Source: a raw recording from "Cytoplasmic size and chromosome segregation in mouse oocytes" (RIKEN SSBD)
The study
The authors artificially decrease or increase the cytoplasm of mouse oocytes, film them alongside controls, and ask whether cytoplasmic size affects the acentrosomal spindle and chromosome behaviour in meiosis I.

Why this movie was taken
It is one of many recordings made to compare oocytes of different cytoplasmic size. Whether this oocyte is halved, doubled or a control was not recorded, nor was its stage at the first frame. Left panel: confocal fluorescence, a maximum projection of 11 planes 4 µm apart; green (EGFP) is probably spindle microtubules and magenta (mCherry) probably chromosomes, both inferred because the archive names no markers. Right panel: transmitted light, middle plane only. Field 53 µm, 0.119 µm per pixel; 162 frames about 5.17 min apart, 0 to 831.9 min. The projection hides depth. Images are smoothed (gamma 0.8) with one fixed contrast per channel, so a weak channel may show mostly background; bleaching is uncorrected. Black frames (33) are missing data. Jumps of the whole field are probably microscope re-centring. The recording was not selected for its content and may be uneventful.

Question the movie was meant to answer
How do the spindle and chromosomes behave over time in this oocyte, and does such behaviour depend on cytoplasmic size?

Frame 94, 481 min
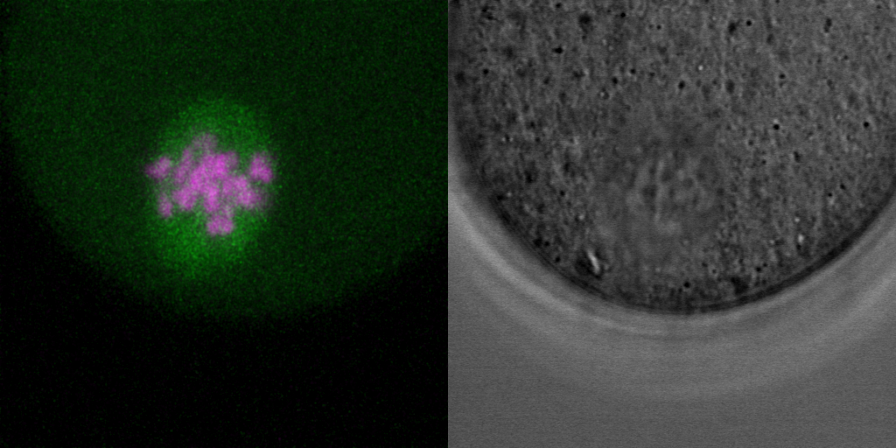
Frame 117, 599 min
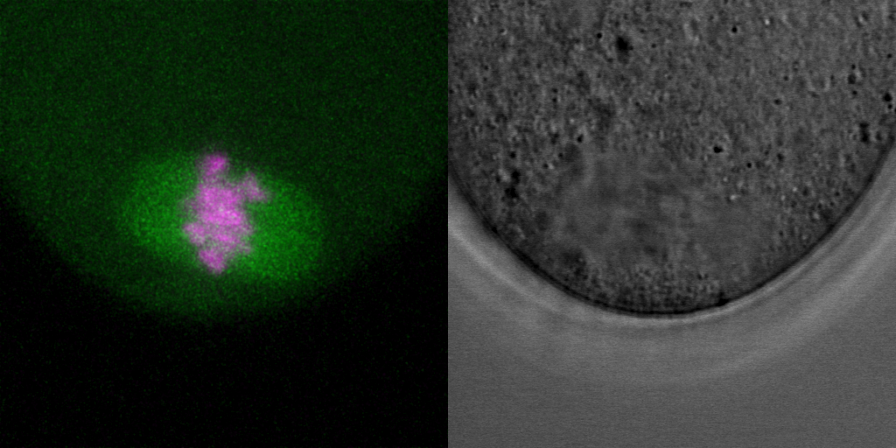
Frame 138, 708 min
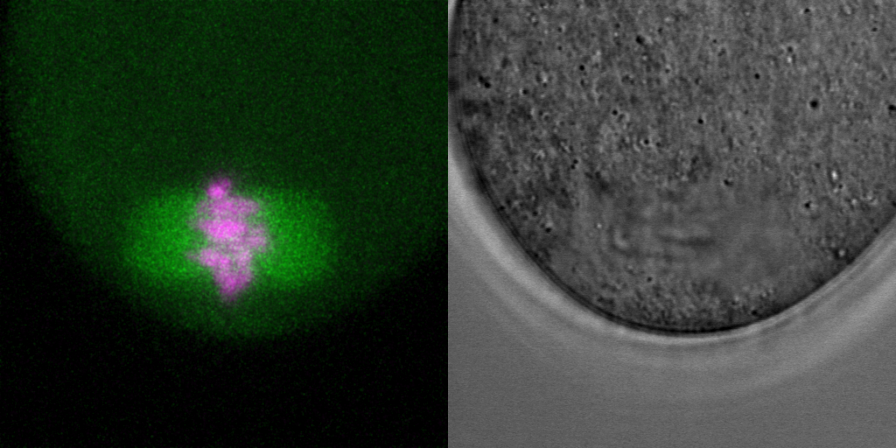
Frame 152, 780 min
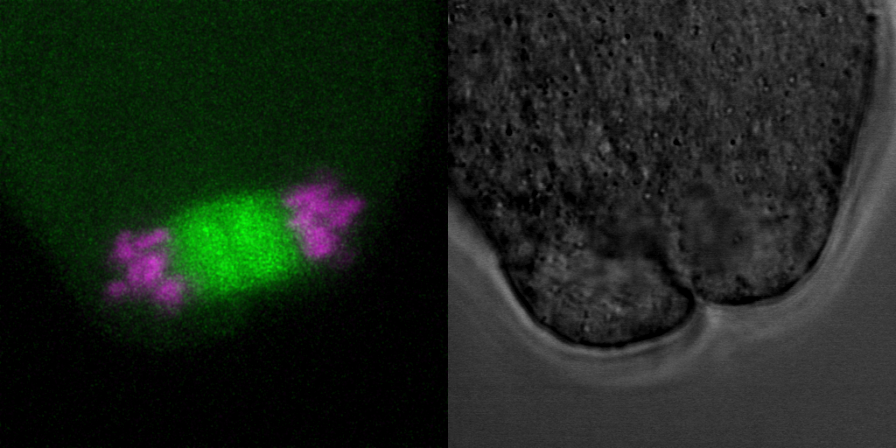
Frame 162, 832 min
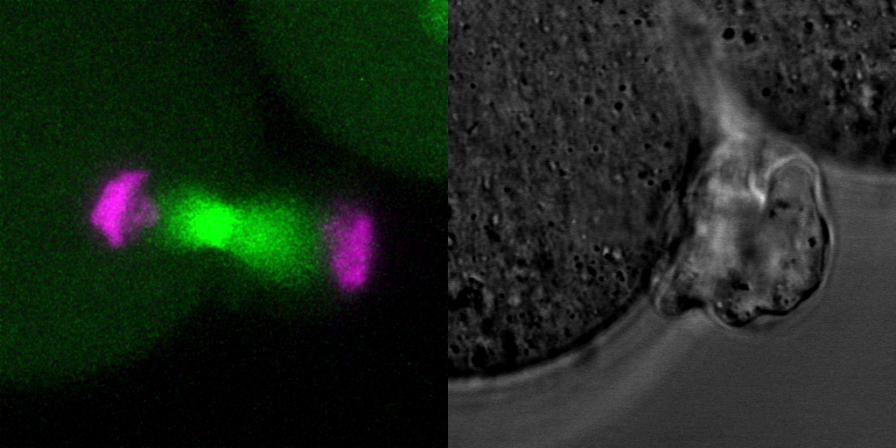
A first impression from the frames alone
Broadside anaphase makes two bulges on either side of a one-sided furrow, and one bulge is then abandoned. Seen: the cortex notches opposite the midzone by 775 min, two bulges flank it at 780 min, and by about 801 min only the bulge holding the outer set remains. Established: midzone signals position furrows, and chromatin can induce cortical polarity. Inference: each chromosome set may start its own polar-body-like cortical domain and a competition breaks the symmetry. The notes say other oocytes in the set also bulge on both sides, so it may be a regular route when the spindle has not migrated. What selects the winning bulge is unexplained.

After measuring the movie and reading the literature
Dividing egg makes two bulges, keeps one
When this mouse egg divided with its spindle lying flat under the surface, the surface dented on one side and a bulge formed beside each chromosome set, then within about 10 unfilmed minutes one bulge had become the polar body and the other was gone, a sequence well described for the egg's second meiotic division but less for the first.

What could not be tested comes first. No cortical marker was imaged, depth is lost in the projection, and the frame in which one bulge disappears is missing. Cause, and choice of winner, therefore stay open.

The event itself is real. In metaphase this oocyte's spindle lies nearly flat beneath the surface, 78-84 deg from the oocyte radius. The chromosome sets separate at 770 min under a smooth cortex. At 775 min transmitted light shows a notch facing the middle of the spindle, and by 785 min two lobes flank a deep cleft, one beside each set. By 801-806 min the axis is 6-12 deg from the radius and the right set is in the polar body; already at 796 min the surface where the left lobe stood fits a 27 um circle to 0.2 um.

Projection cannot have created the notch, which is in a single transmitted-light plane, but it may hide it: at 775-780 min the fluorescence outline shows none above noise. It also makes distances to the cortex unreliable. Those distances speak against a simple rule: the extruded set was nearer at the first anaphase frame in 2 of 3 oocytes, not in this one, and the order flips in two. Here the larger lobe lost (hand reading).

Of four oocytes viewed, three divide. L12 and L19 clearly show two bulges, one of which disappears. L46 has two lobes but sets of already unequal depth; its small lobe, beside the retained set, persists as a vesicle about 9 um wide without chromosomes. It may be a bleb. L31 never reaches anaphase. Treatment is unknown, so nothing follows about cytoplasmic size.

The nearest paper opened, PMC8448345, describes this sequence in meiosis II: invagination opposite the central spindle, two protrusions, rotation, and collapse of the protrusion over the retained cluster. PMC3179692 describes the one-sided furrow there. For meiosis I, PMC6168559 cites a report of parallel spindles rotating after anaphase, and Mos-depleted oocytes can furrow on one side (PMC7341875).

The reader's idea that each set starts its own cortical domain fits the geometry only. A one-sided furrow could push up both flanks, and the spindle turns only about 22 deg in the image, so movement of the cell body may supply much of the apparent rotation. The source abstract does not mention this; its full text was not found.

Verdict: observation confirmed; mechanism untested; a meiosis I case of a known kind. What is left as new is modest: two clear meiosis I cases, and one vesicle of uncertain origin.

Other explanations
1) Furrow-only: a one-sided furrow cuts in and the flanks bulge passively, as PMC7341875 argues for Nampt-depleted MI oocytes. For: notch and left bulge appear together at 151 in L12; no cortical marker. Against: both flanks stand beyond the notch at 152-153, but that also follows from ingression. About 45%; compatible with rotation.
2) Fold of the body in one plane. For: absent from the projection at 151-152. Against: by 153 in the projected outline; seen again in L19. About 10%.
3) Whole-oocyte turning or re-centring makes the bulge vanish. Re-centring cannot change axis against radius, which falls from about 80 to about 10 deg, but turning or sideways movement of the body can contribute. About 10% as the full account.
4) Nearer set wins. Extruded set nearer at the first measured anaphase frame in 2 of 3 (L46 9.8 against 12.7 um; L19 11.9 against 12.9), not in L12 (11.3 against 9.1). The order flips in L12, and in L19 at 97 (9.9 for the eventual winner against 8.2) and back at 98 (7.0 against 7.7). Cannot tell.
5) Neighbour contact selects the winner. A neighbour lies by the winning bulge in L12 and near both lobes in L46; in L19 another body is nearer the loser. Not supported.

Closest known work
Nearest opened: PMC8448345 (passages), mouse meiosis II: cortex facing the central spindle invaginates, two protrusions form over the DNA clusters, the spindle rotates, the protrusion over the internalized cluster collapses; extruded cluster nearer beforehand in 76.4%. Same sequence; differs in division and in being activated eggs. Left as new: one clear case each in two meiosis I oocytes.
PMC3179692 (passages): MII; midzone induces a unilateral furrow; cap protrusion and invagination are distinct forces.
PMC6168559 (passages): MI; protrusion follows anaphase onset around the leading pole; cites a contrasting report (its ref. 16, Elbaz 2010, not opened) that a parallel MI spindle rotates 90 deg after anaphase. Two protrusions mentioned only for MII in the passages read.
PMC7341875 (passages): MI; Mos depletion gives deep unilateral furrows in over a third of cases; Nampt depletion gives bulges that are not true protrusions.
PMC7125192 (passages): soft cortex in MI; nothing on two bulges there.
PMC3690527 (listing only, not opened): Cdc42 in polar body protrusion.

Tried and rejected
Convexity-defect depth on the fluorescence outline: too noisy to time the notch. Free-radius circle fits: pulled by neighbour or polar body after 155 in L12, in most L46 frames (R 16-28 um with residuals over 2 um, or runaway) and in L19 from 94 (R 18-55 um); replaced by fixed-radius fits in L12 only, so no angle series is claimed for L46 or L19 in anaphase. Set-to-edge distance as predictor: inconsistent; projection-limited; values for the extruded set become threshold-dependent from 153. Bulge size as predictor: fails in L12 (larger lost), holds in L46 (larger won), not measured in L19. Laboratory-frame body motion across 153-155: not attempted, because of the missing frame and field jump. Vesicle cytoplasm reading at 125 is unreliable: the reference patch lay near the cell edge and the vesicle overlaps the cell.

